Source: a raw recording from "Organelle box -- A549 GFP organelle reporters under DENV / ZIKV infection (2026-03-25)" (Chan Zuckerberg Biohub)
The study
Live A549 human lung adenocarcinoma cells, each well carrying one GFP-tagged organelle marker (NPM1, H2BC21, ACTB, SLC3A2 or G3BP1), were imaged in 3D every 6 hours on a spinning-disk confocal, in two uninfected wells, a Dengue-virus well and a Zika-virus well. The collection lets each marker be compared across these conditions.

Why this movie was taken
It is one field of an uninfected control, well A4, one of 17 uninfected fields with this marker (wells A4 and B4); fields of one well may overlap and are not independent replicates. Left, grey: GFP-tagged SLC3A2, a plasma membrane marker, as a maximum projection that may not span the cells' whole depth, shown at gamma 0.7 with fixed contrast; the brightest parts can saturate. Right, grey: label-free phase reconstructed from brightfield, one plane. Scale 0.353 µm per pixel. Only 4 frames, at 0, 6, 12 and 18 h after the first, so cells may move, divide or detach unseen between frames. No virus was added to this well. Bleaching, drift and focus are uncorrected. The field was not chosen for any event.

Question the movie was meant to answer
Without virus, do the SLC3A2 signal, cell shape and cell coverage change over 18 h, and if so how?

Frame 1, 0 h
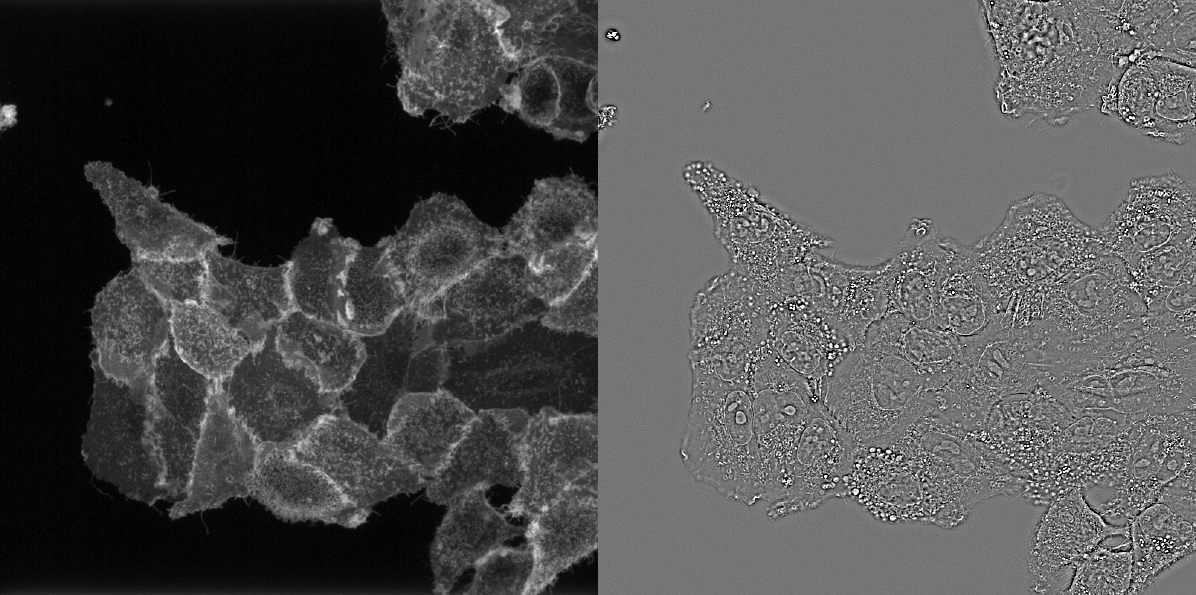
These A549 cells, which derive from alveolar epithelium, are growing as a cohesive but subconfluent sheet, with open substrate still available for spreading. Their GFP tag is on SLC3A2 (CD98hc), a single-pass glycoprotein known to carry amino-acid transporters such as LAT1 and xCT to the plasma membrane and to bind β-integrins, linking nutrient uptake to adhesion and growth. With no virus added, the experiment asks how much this membrane signal, cell shape and coverage drift on their own over 18 h.

At the start the cells look healthy and interphase. SLC3A2 outlines nearly every cell and is strongest along contacts, where two membranes meet and stand edge-on, so brightness there need not mean enrichment. The fine mottling over cell tops probably reflects microvilli and small folds. Cells at the free margin extend thin protrusions, either filopodia or retraction fibres. Neighbours differ in signal: broad, probably thinner cells inside the sheet are dim, which could reflect expression or less folded membrane. Two similar cells at the upper margin share an especially bright seam; they may be recent daughters, though no division was seen. Phase shows flat nuclei with nucleoli and, in some cells, many refractile granules, possibly lipid droplets or lamellar bodies. No clearly rounded mitotic cell is evident.

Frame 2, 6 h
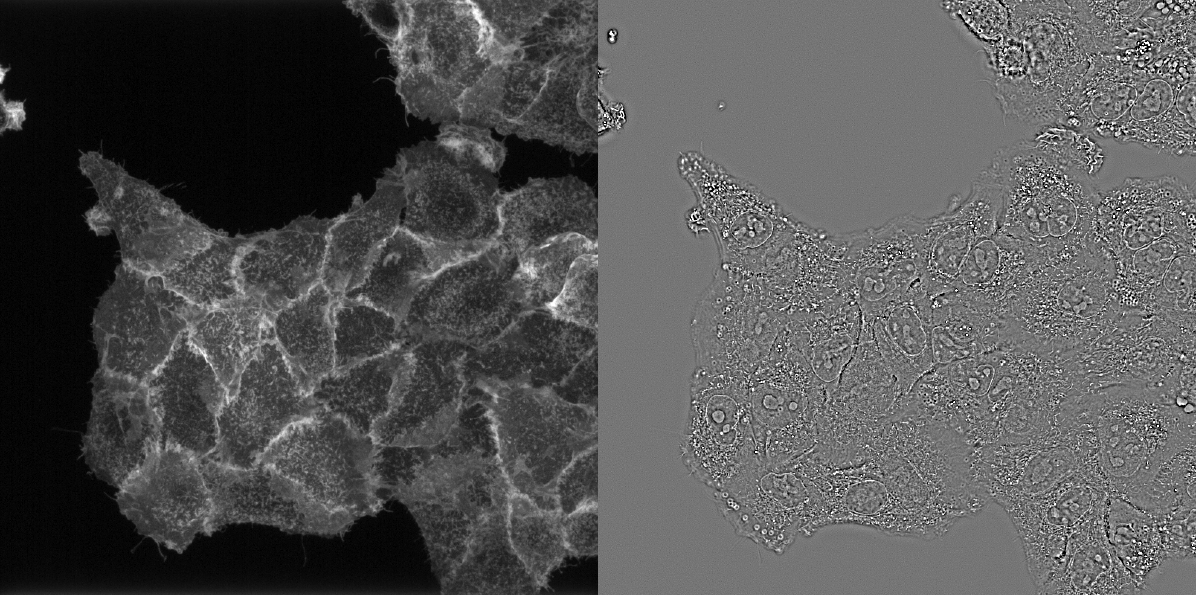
Over these 6 h the sheet spreads into open substrate and its cells rearrange while largely holding together, raising coverage from about 53% to 61% of the field. The margin facing the upper island has advanced until only a narrow gap separates them, and small holes among the lower cells have closed. The long outer edge has barely moved, but the lower free corner has pushed out by about 12 µm, so expansion is local rather than whole-field drift. The leading cell, which appears to hold two touching nuclei, carries a bright, pleated SLC3A2 patch where it faces the island, probably a ruffling lamella with stacked membrane. Rac-driven actin protrusion, with integrin adhesion, is the likely engine, though neither is labelled here.

Inside the sheet, more compact polygonal cells with speckled tops now occupy the area where broad, dim cells lay. Those cells may have contracted or been displaced, or divided unseen; six-hour gaps prevent tracing them. No contact is now as bright as the earlier seam, although a similar pair still meets nearby, which suggests that contact was remodelled rather than lost. SLC3A2 stays at the surface and along junctions, with less contrast between neighbours and a mean over the cells about 8% higher, too small a step to interpret alone.

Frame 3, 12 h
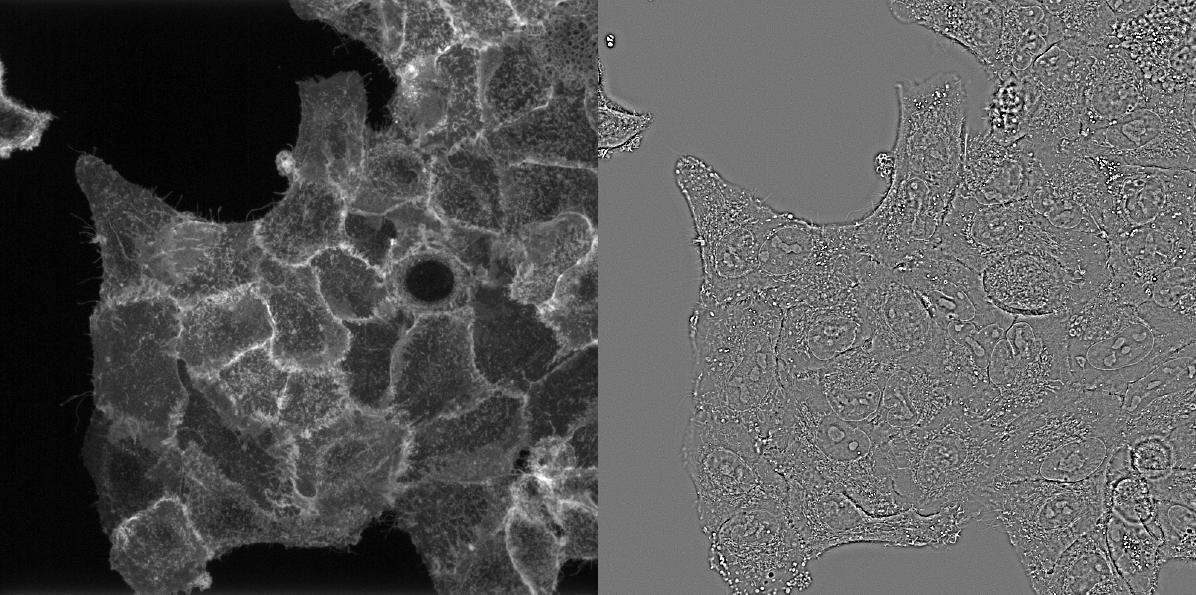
The two islands have now joined: the gap left at 6 h is filled by cells bordered by continuous SLC3A2-marked contacts, and only a notch beside the junction remains. The pleated patch is gone, as expected if that ruffle was temporary and protrusion there stopped once neighbours met. Closing that gap is only a small part of the gain, as coverage goes from about 61% to 70%. A cell beside the notch stretches a broad process into open substrate, the upper island spreads along its own margin, and the lower free corner keeps advancing, while the long outer edge again barely moves. The cells therefore spread on several free fronts at once.

Within the sheet, one cell has probably rounded for mitosis. SLC3A2 rings a dark oval, but phase shows a rounded, granular cell there with no clear nucleus, so it is not a hole. Its interior lacks the membrane marker, and its upper and lower surfaces probably lie outside the projected depth. No chromosome plate is visible, so the stage stays open. Two small round cells at the lower right, each about 15 µm across and meeting at a bright contact, could be new daughters; their matched size favours this over detachment, but one frame cannot decide.

SLC3A2 remains at the surface, with neighbours still unequal and the mean over the cells up by about another 5%.

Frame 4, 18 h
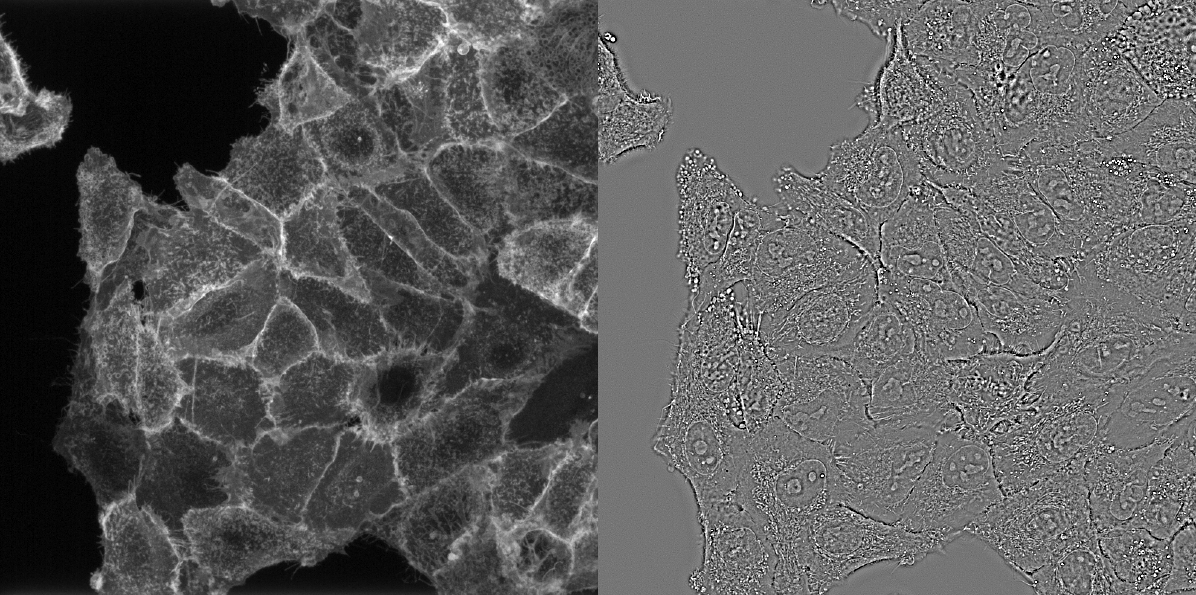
The sheet keeps filling in by spreading and rearranging its cells: the notch left at 12 h is covered, and cells have moved into the bay along the upper margin. The broad process beside the notch is gone, its cell withdrawn or displaced, so individual protrusions turn over while coverage rises as fast as before, from about 70% to 79%. The long outer edge, nearly static before, has now moved outward by roughly 7–10 µm along its lower part, and the separate upper-left cells reach toward the sheet.

The ringed cell is no longer where it was. Narrow, side-by-side cells lie nearby and could be its respread daughters, but a compact, dark-centred cell with spiky edges about 45 µm away could also be the same cell, displaced. The small round cells at the lower right have given way to flattened, nucleated neighbours sharing a straight, bright contact, which favours division and respreading over detachment. At the outer margin, two compact, granular cells occupy the place of a broad, dim one, possibly through division or contraction; a small hole has opened beside them, so contacts can also pull apart.

Over 18 h, then, the sheet grows mainly in cell number: a rough count rises from about 30 to nearly 50 cells in the field, with area per cell close to 700 µm² at both ends. SLC3A2 stays at surfaces and contacts, and its mean over the cells ends about 18% higher, a modest rise that focus, projection depth or more contacts could produce.

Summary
These A549 cells behave as a cohesive but mobile epithelial sheet. Contacts hold most cells together while marginal cells spread onto free substrate, and neighbours exchange places inside. SLC3A2, known to carry amino-acid transporters and bind β-integrins (PMC10562705), marks surfaces and junctions throughout; its function is not tested here.

At 0 h the sheet and upper island are separate, with gaps between lower cells. By 6 h the sheet has advanced toward the island, with a pleated, probably ruffling patch at its front, and the lower gaps have closed. By 12 h the two groups have joined along continuous contacts, the patch is gone, the lower corner has spread further, and one cell has rounded, probably for mitosis. Two small, matched round cells at 12 h are replaced at 18 h by flattened neighbours, the best candidate here for a completed division. By 18 h the notch beside the junction is filled, the ringed cell is no longer recognisable, and the outer margin has advanced along its lower part. Spreading, entry from outside the field and division could all contribute; six-hour gaps prevent separating them.

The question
Partly answered. Coverage rises by a similar amount in every interval: about 53, 61, 70 and 79% of the field. Joining the islands accounts for only a small part; several free margins advance. A rough count rises from about 30 to nearly 50 cells, so mean area per cell stays near 700 µm² and the sheet grows by adding cells rather than by stretching them. Individual cells change shape and neighbours throughout, without a lasting shift to one form; rounding is limited to a few cells, clearest at 12 h. SLC3A2 stays at surfaces and contacts in all frames. Its mean over the cells, after undoing the display gamma, rises by about 18%, with almost no saturation. Ground covered by cells in every frame gains about as much, nearly all by 12 h. The rise is not shared by all uninfected wells: another field of this well rises by about 10%, while two fields of the second well fall by about 4%. It is therefore better treated as ordinary variation between fields and wells than as a general trend, and focus, projection depth and the uncorrected optics could contribute. All three of those fields also gain coverage, so that part of the answer is repeated in both wells.

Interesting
1. Neighbours differ in SLC3A2 signal, with dim, broad cells at 0 h and one very dim cell at 18 h. They could differ in tag expression or simply in thickness and membrane folding. The difference is clear, its cause uncertain. Full z-stacks, a second membrane dye and tracking would separate these.

2. A cell in the upper corner shows many dark round spots, about 1–2 µm across, in its SLC3A2 signal and coarse granules in phase, at both 12 and 18 h. Droplets or vacuoles may exclude or indent membrane. I am confident that the pattern lasts, not of its identity. Lipid-droplet and lysosome dyes would test it.

3. At 18 h a compact cell has a dark centre, spiky SLC3A2 edges and granular phase texture. It could be rounding on retraction fibres before mitosis, respreading, being squeezed out, or the ringed cell of 12 h displaced by about 45 µm. A dividing cell with separated chromosome plates in another field of this well has the same dark-centred ring, but undivided, domed cells elsewhere also look dark-centred, so the ring alone does not prove mitosis. Confidence is low. DNA labelling, a caspase reporter and imaging every 5 to 10 minutes would decide.

